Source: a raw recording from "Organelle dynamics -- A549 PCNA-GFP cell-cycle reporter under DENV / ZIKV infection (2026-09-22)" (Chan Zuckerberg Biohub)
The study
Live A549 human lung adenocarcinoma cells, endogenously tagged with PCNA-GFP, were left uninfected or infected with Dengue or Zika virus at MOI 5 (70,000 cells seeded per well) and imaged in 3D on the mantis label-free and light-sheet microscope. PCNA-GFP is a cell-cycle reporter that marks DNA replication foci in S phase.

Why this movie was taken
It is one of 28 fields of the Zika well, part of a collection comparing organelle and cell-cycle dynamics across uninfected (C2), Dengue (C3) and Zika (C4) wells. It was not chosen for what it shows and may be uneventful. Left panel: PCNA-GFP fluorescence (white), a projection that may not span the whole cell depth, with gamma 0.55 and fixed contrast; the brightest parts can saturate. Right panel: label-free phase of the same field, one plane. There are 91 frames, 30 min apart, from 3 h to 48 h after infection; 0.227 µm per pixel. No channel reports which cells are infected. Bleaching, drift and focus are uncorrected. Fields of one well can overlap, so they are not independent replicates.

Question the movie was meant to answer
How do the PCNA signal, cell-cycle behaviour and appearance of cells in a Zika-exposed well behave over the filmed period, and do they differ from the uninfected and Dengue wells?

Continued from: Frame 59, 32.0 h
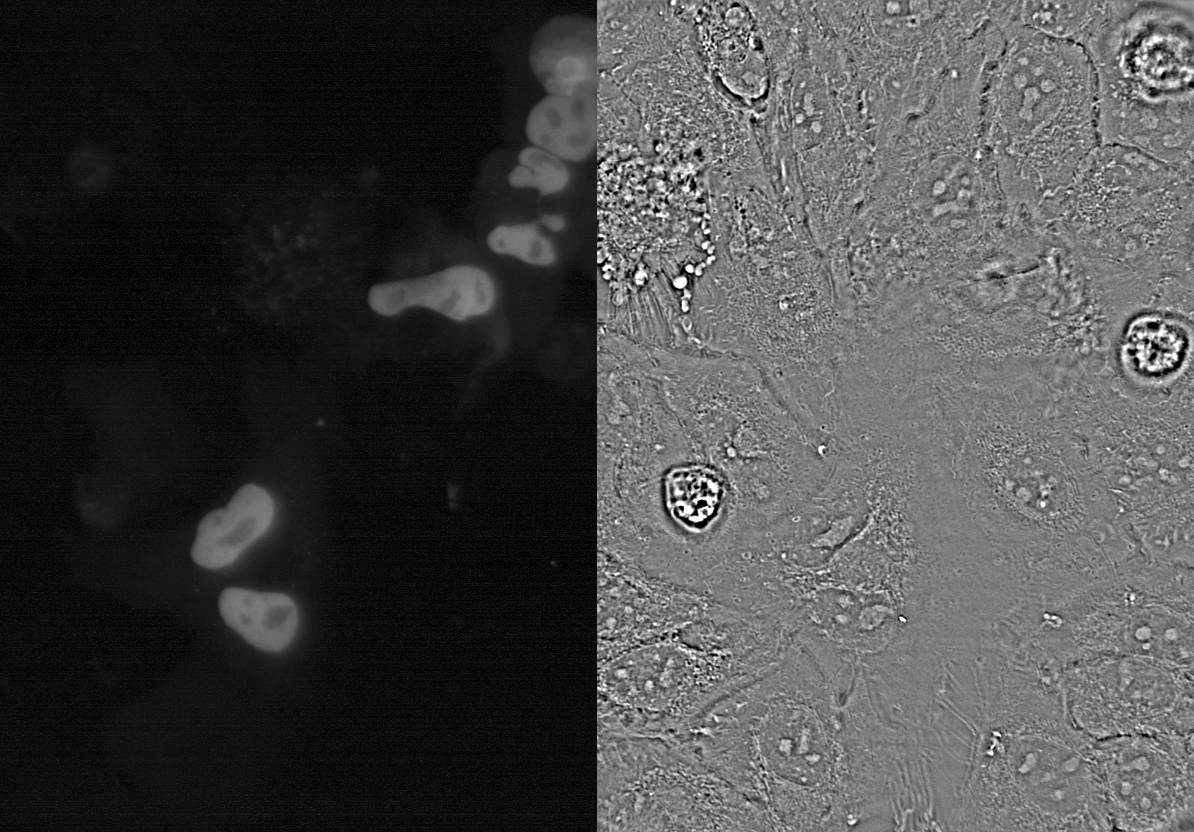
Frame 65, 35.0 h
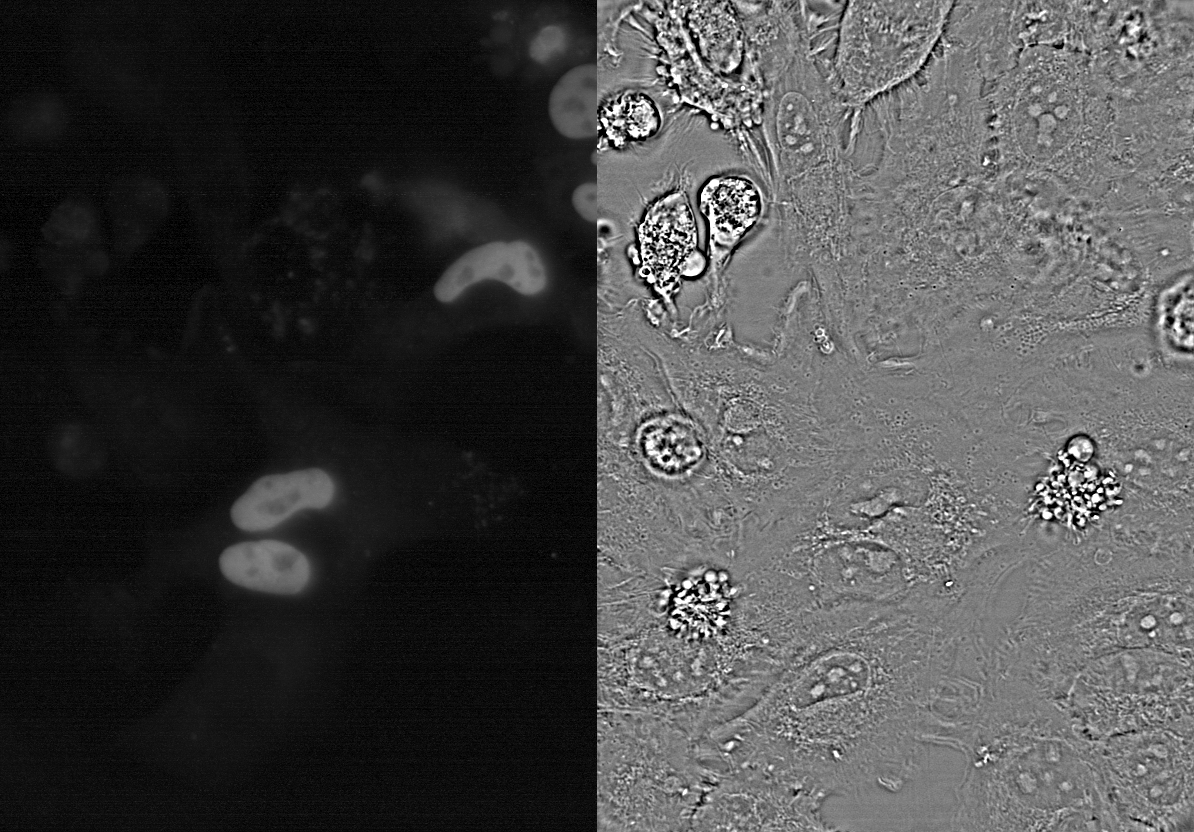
Cell death now spreads through the field: cells that were flat shrink abruptly into blebbing masses, as apoptotic actomyosin contraction would cause. The left-border cell rounds up by 32.5 h, and its neighbour follows by 33.5 h. Neither respreads, making recovery less likely, although by 35 h both are smoother and still tethered, without obvious lysis. A flat cell at right collapses between 32.5 and 33 h, leaving retraction fibres, and another collapses at lower left by 34.5 h. At upper right, a rounded PCNA-positive cell sheds dim lumps around a shrinking, very bright core, as when an apoptotic nucleus condenses. This timing would suit Zika cytopathic effect, but infection is unmarked and light stress or death signals between neighbours remain possible.

The surviving sister nuclei rotate to lie side by side, PCNA still smooth about 30 h after mitotic exit. A p53-dependent G1 arrest, which failed cytokinesis can trigger in A549 cells (PMC5287111), is a plausible guess. The elongated nucleus bends as it migrates, and the horseshoe nucleus largely leaves view. Above the bent nucleus a diffuse PCNA-containing body without a clear nucleus appears over the dead central cell's granular remains, perhaps a sealed fragment of it. Faint puncta persist around the neighbouring unlabelled nucleus and also appear near the collapsed right-hand cell, favouring autofluorescence over replication.

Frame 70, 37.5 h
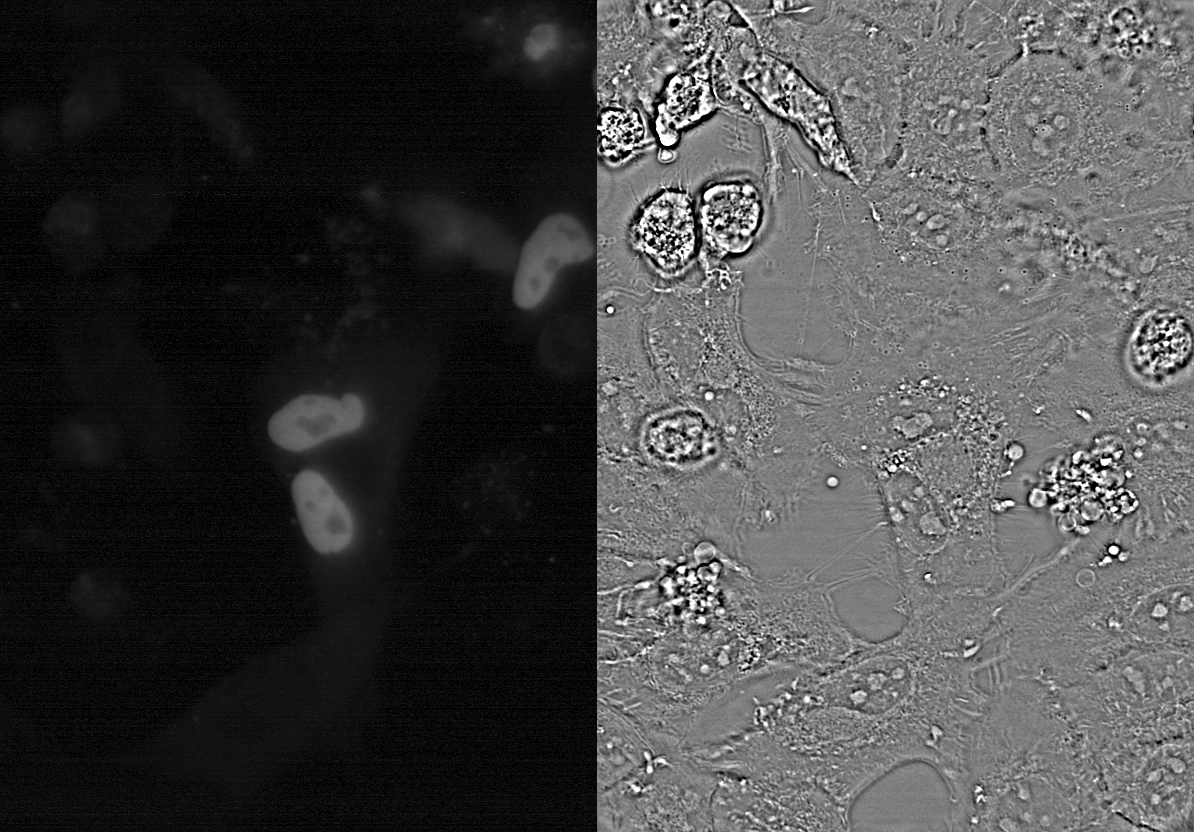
Cell collapse continues, and the monolayer opens up around the dying cells. At upper left, the bead-edged cell contracts into a compact lobed mass by 36 h, and the long flat cell beside it shrinks into a granular spindle by 36.5 h. Neither respreads. Another upper cell draws in to a spiky outline at 36 h but is flat again by 36.5 h, so abrupt contraction can be reversible and does not by itself mean death. The right-hand blebbing body loosens into larger vesicles and nearby fragments, consistent with late apoptosis, while the left pair sheds most of its tethers and rounds together. Zika cytopathic effect fits but remains unproven.

The sister nuclei move about 18–20 µm toward the upper border, and the trailing one turns steeply. Bare gaps now reveal one outline around both nuclei and their organelles, strong support for a binucleate cell. PCNA stays smooth, consistent with prolonged G1; a small bulge on the leading nucleus probably reflects cytoskeletal strain.

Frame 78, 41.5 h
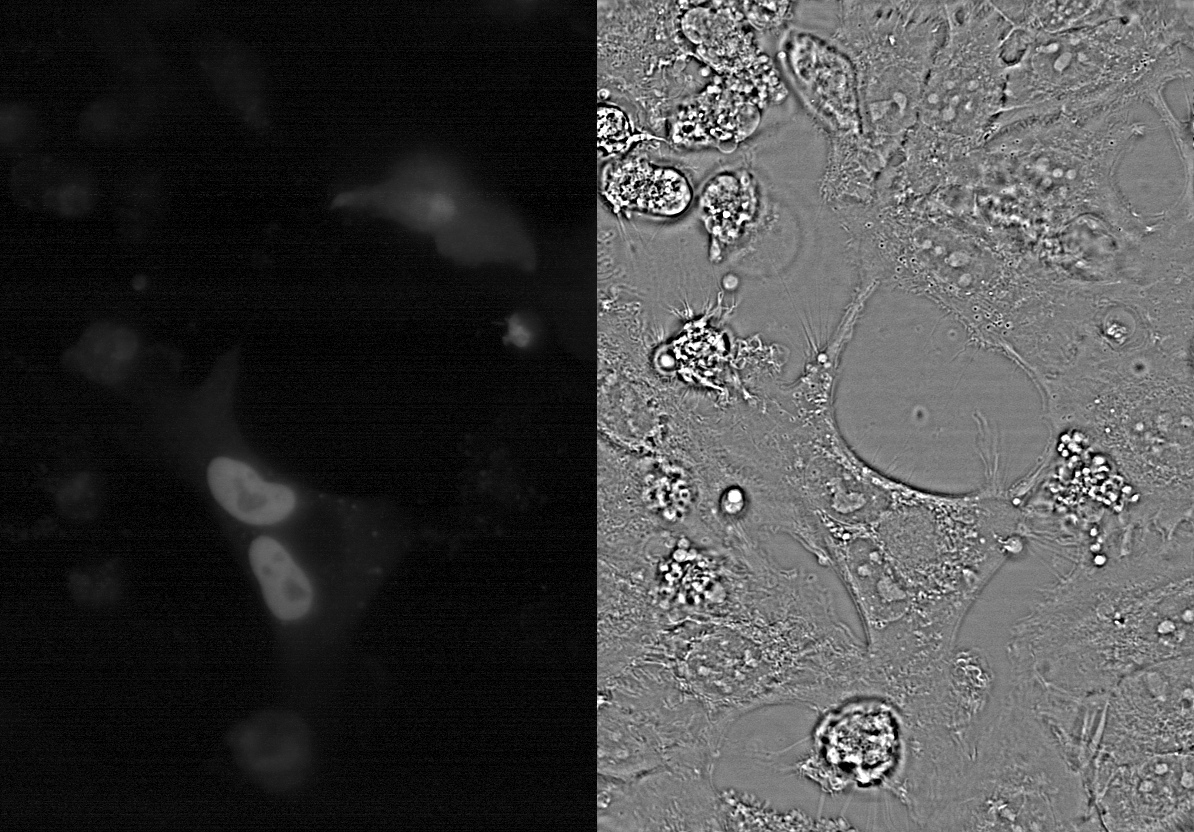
Collapse of neighbouring cells continues to open the monolayer, and the surviving binucleate cell recoils from the ground it was crossing. Two flat cells, one at the left and the other PCNA-dim below the sisters, shrink into blebbing masses by 40 h and are compact by 41 h. Actomyosin contraction in early apoptosis fits, though death is not yet certain. One of the rounded left pair also inflates a clear membrane balloon, suggesting secondary necrosis. In contrast, an upper-right cell contracts to a star at 39 h and flattens again by 39.5 h, so cells can still recover. Zika remains a possible cause, not a demonstrated one.

The sister nuclei advance until about 40 h, then retreat together about 25 µm within an hour as a concave cell edge forms around bare ground. Its stretched arm shortens by 41.5 h, probably because adhesions release under tension. The nuclear bulge smooths out, supporting transient strain, while PCNA stays focus-free, consistent with prolonged G1.

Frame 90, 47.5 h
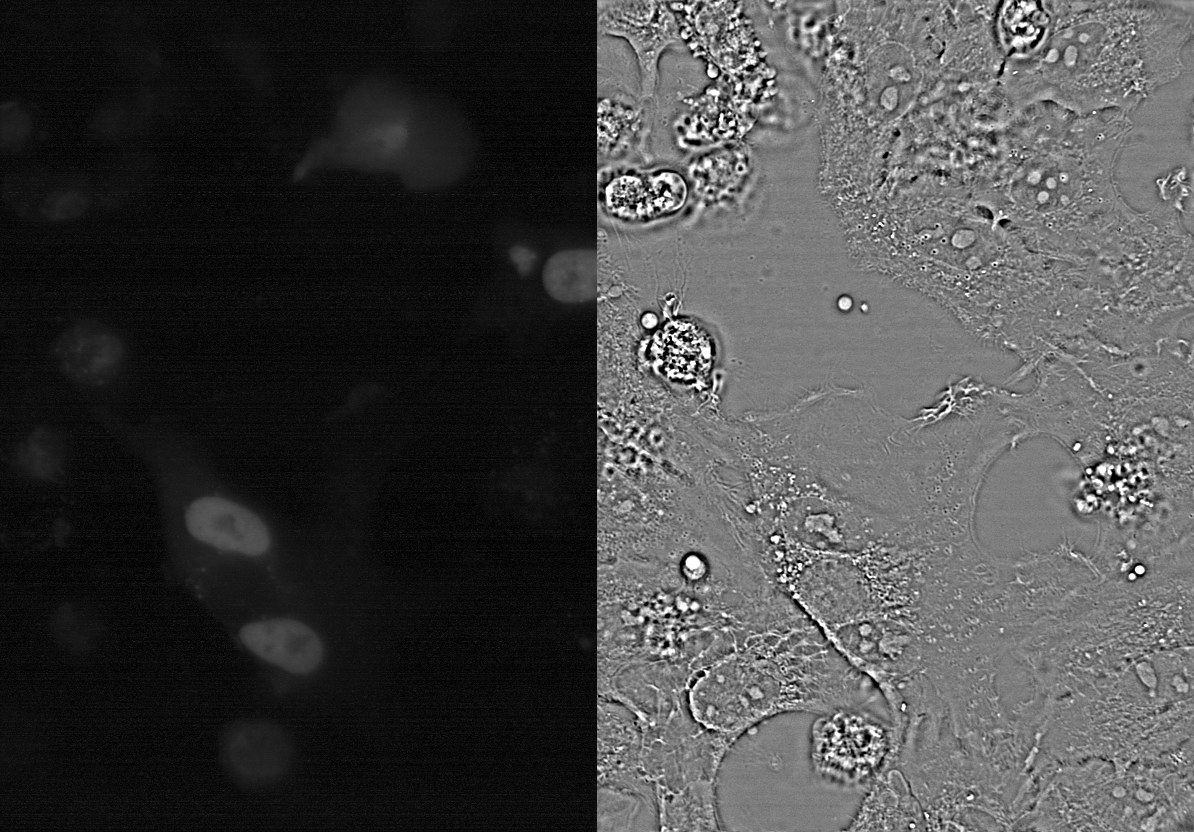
The surviving binucleate cell goes through a cycle of stretch, release and respreading. By 42.5 h it is a taut spindle anchored toward the upper-left rounded cells, with its nuclei pulled about 42 µm apart inside one outline. By 43.5 h the anchor is gone, the nuclei are about 29 µm apart, and a broad lamella with ruffles is spreading over the bare ground. Faint PCNA-GFP in the ruffles marks them as thick folds of cytoplasm, probably pushed up by actin polymerization. The cell advances until about 45.5 h, then swings back, still spread.

Both nuclei keep smooth PCNA and visible nucleoli about 42 h after mitotic exit, fitting prolonged G1 or arrest. The PCNA-positive nucleus that enters at the right border also lacks clear foci.

The left and lower cells that collapsed by 40 h remain round, making death more likely. From about 46 h a granular, already rounded body moves into view at the upper border beside a flat, intact nucleus, more like another collapsed cell than a dividing one. Infection is unmarked, so Zika's role stays unresolved.

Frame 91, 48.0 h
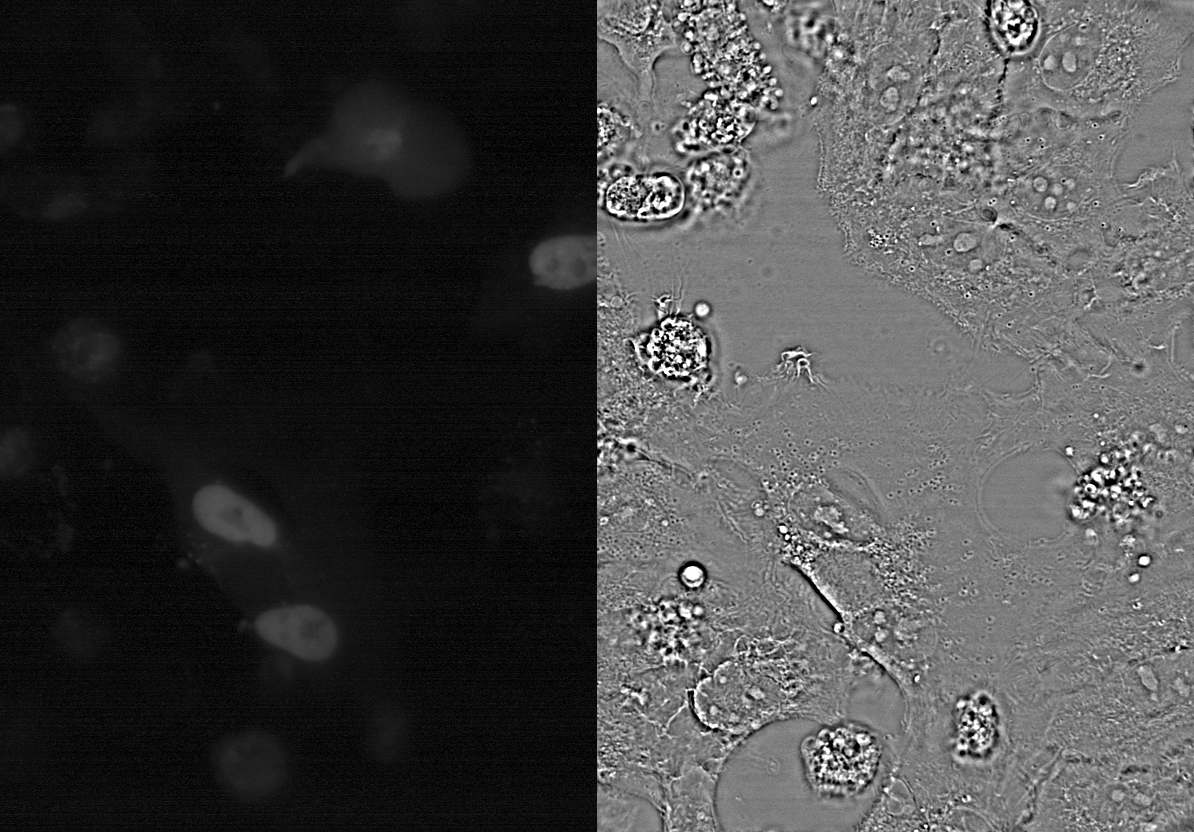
The surviving binucleate cell keeps exploring with its lamella, and its two nuclei shift together. The large ruffle at its far margin is gone, and a smaller one stands on its upper edge, suggesting that actin-driven protrusion has moved. Both nuclei advance about 3 to 4 µm toward the open ground, while bare ground appears beside the taut rear edge, as expected if trailing adhesions are releasing. The enclosed gap to the right narrows, probably as surrounding lamellae spread.

PCNA remains smooth in both sister nuclei and in the right-border nucleus, so no late S-phase entry is visible; prolonged G1 or arrest remains the best reading for the sisters. A granular round body with faint PCNA-GFP appears below them without obvious retraction fibres, so it may be a settling dead cell rather than a fresh collapse. The granular round body at the upper border shows no division.

The filming ends with early cycling followed by widespread collapse; attributing that to Zika needs infection markers and the comparison wells.

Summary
PCNA is smooth in nuclei outside S phase, clusters where DNA is copied, and spreads through the cell in mitosis. These A549 cells cycled early and collapsed later. A cell with a metaphase-like plate at 3 h exited mitosis roughly, blebbing and shedding cytoplasm, and by 5.5 h had two nuclei, probably in one binucleate cell. An upper nucleus left S phase at about 11 h and had divided by 13.5 h. Its neighbour replicated from about 6.5 to 19 h and was in mitosis at 21 h, leaving a cell with a horseshoe nucleus. The large central cell was smooth at 3 h, finely speckled from 9–9.5 h and coarsely clustered by 23.5 h. It contracted abruptly at 25.5 h, lost its foci by 26 h and nuclear containment by 28 h, then leaked PCNA until 30.5 h, a necrosis-like death. Whether it finished replicating is uncertain. Unlabelled neighbours still divided at 27–28 h. From about 32 h, many neighbours shrank into blebbing masses, probably often dying, although some respread, and bare ground opened. The binucleate cell survived to 48 h with smooth PCNA, migrating and respreading.

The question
This movie answers the question partly. Replication starts, progresses and can finish, with divisions at 13.5, 21 and 27–28 h, so there is no early, field-wide block to S phase or mitosis. No nucleus shows clear foci after 25.5 h, and rounded or fragmented bodies accumulate from about 28 h. Few PCNA-positive nuclei remain by then, so an arrest is not established.

Comparison fields of the same experiment suggest a difference from uninfected cells. In three uninfected fields, cells stay spread and become denser, rounding is mostly brief and mitotic, and some nuclei still carry foci late in the movie. A second Zika field also loses its foci, with none after a labelled cell divides at about 31 h, and gathers lasting rounded bodies. The one Dengue field inspected has such bodies by 25 h, so the collapse is not specific to Zika. These few fields come from one well per condition and were compared mainly by eye. The healthier uninfected fields make light stress or crowding alone less likely, and a virus-linked effect more likely, but infection is unmarked. Other work also gives caution: wild-type A549 cells resisted Zika killing at low dose, whereas cells lacking RIG-I shrank and blebbed (PMC7349056). Unequal focus, bleaching and dim reporter expression limit intensity comparisons.

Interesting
1. The binucleate cell shows no S-phase foci for about 42 h after mitotic exit (32 and 48 h). It may be a p53-dependent G1 arrest after failed cytokinesis, a response reported in A549 cells (PMC5287111), although such a checkpoint is disputed in other cells (PMC554097). I am fairly confident of binucleation and the lack of foci, but not of the cause. Membrane labelling, p21 staining, EdU and p53 knockdown would test it, with uninfected binucleate cells as controls.

2. The central cell collapses during an S phase of about 16 h, then loses its foci and dies (25.5–30.5 h). Replication stress or viral stress could link these events, or they could coincide. The sequence is clear; the link is a guess. γH2AX and RPA staining, a viral RNA or E-protein marker, a membrane-permeability dye, and caspase or necroptosis inhibitors would help.

3. Contraction has two outcomes: some cells stay compact, while others respread within about half an hour (36–36.5 h and 39–39.5 h). Reversible actomyosin contraction may precede commitment to death. I am moderately confident. Myosin and caspase reporters, ROCK inhibition and lower light doses would test this.

